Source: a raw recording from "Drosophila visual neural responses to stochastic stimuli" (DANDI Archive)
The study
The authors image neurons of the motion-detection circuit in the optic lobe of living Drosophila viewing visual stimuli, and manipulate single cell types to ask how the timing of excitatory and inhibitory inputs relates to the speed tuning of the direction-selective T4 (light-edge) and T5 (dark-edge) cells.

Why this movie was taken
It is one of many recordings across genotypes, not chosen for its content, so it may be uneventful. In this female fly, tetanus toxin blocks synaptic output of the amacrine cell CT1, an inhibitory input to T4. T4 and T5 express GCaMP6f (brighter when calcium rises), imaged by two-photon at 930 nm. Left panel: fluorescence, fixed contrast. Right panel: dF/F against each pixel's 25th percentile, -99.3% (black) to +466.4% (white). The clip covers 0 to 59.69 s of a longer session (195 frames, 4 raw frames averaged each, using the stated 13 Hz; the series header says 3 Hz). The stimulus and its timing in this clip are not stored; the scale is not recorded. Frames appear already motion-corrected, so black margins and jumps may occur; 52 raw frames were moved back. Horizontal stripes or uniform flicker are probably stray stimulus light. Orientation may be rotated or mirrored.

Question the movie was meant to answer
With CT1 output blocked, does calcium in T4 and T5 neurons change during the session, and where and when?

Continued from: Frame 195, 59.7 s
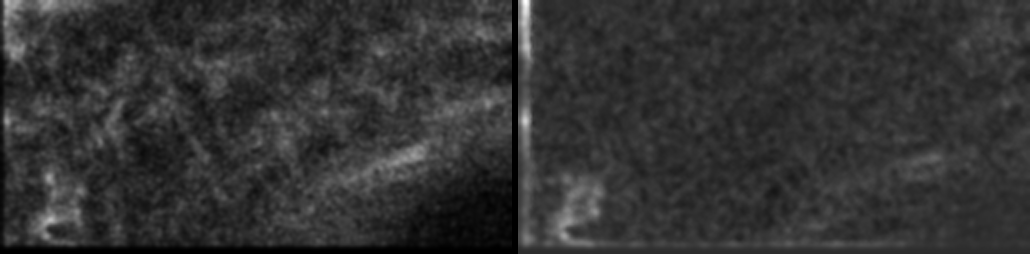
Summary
T4 and T5 neurons compute local motion by combining inputs from neighbouring points of the eye; GCaMP6f reports the resulting calcium in their neurites. Here CT1, a GABAergic cell contacting both T4 and T5 (PMC6338461), should be silenced. Calcium was mostly near baseline at 0 s, then rose in scattered, changing sets of arbors, with near-complete rest between many episodes (for example 16.9, 22.8, 40.6 and 57.2 s). A branched arbor saturated dF/F at 20.3 s and was only modestly raised by 21.5 s; it probably responded again at 38.8 s. Distant sites were active together at 28.6 s, and between 33.2 and 35.4 s activity passed among varicosities at the neuropil's edge, then to a neurite nearer the unlabelled corner. A compact group responded from 50.2 s, a hooked neurite and a fibre bordering that corner stayed raised from 51.7 s to about 54.5 and 56 s, and a looped neurite remained active at 59.7 s. A typical local response stayed above half its peak for about 1.2 s, ending probably through waning drive, remaining inhibition and calcium clearance. Tissue shifts near 10 to 11.5, 24 to 25.5 and 32.6 s make brightness there less certain.

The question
The movie answers this partly. Calcium clearly changes, locally and repeatedly: in the branched arbor at 19.4 to 20.9 s, the mid-neuropil arbor from 23.7 s, the chain of varicosities and distant compact neurite at 28.6 s, the edge cluster at 33.2 to 35.4 s, the compact group from 50.2 s and the looped neurite near 59.7 s. Frames at 16.9 and 57.2 s show recovery, and resting fluorescence shows no lasting rise over this minute. Two control recordings from the same dataset also show sparse, local, transient responses with rest between, so that pattern is not specific to losing CT1. The movie cannot separate T4 from T5, evoked from spontaneous activity, or lobula plate layers. What losing CT1 output changed needs matched stimuli, more flies and the rest of the session.

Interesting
First, activity changed hands among neighbouring varicosities between 33.2 and 35.4 s, and some sites were used repeatedly: the beaded neurite at 9.2 and 14.2 s overlaps one branch of the arbor active at 20.3 and 38.8 s. This could be motion crossing and recrossing receptive fields, or uneven calcium within one arbor. I am confident of the sequence, unsure of the cause. Sparse single-cell labelling with receptive-field mapping would test it.

Second, fibres beside the unlabelled corner stayed raised for seconds (about 33.5 to 39 s and 51.7 to 56 s), outlasting most neurites. They may be axon bundles with sustained drive or slower clearance. Confidence is moderate to low, because focus changes may contribute; a calcium-insensitive red marker and volumetric imaging would help.

Third, responses here lasted longer (median about 1.2 s at half peak) than in the two controls (about 0.6 to 0.7 s), while two other CT1-blocked flies gave about 0.9 to 1.2 s. Prolonged responses would suit lost inhibition, but stimuli, imaged region and brightness were not matched and few flies were compared, so confidence is low. Identical stimuli across many flies of both groups would test it.

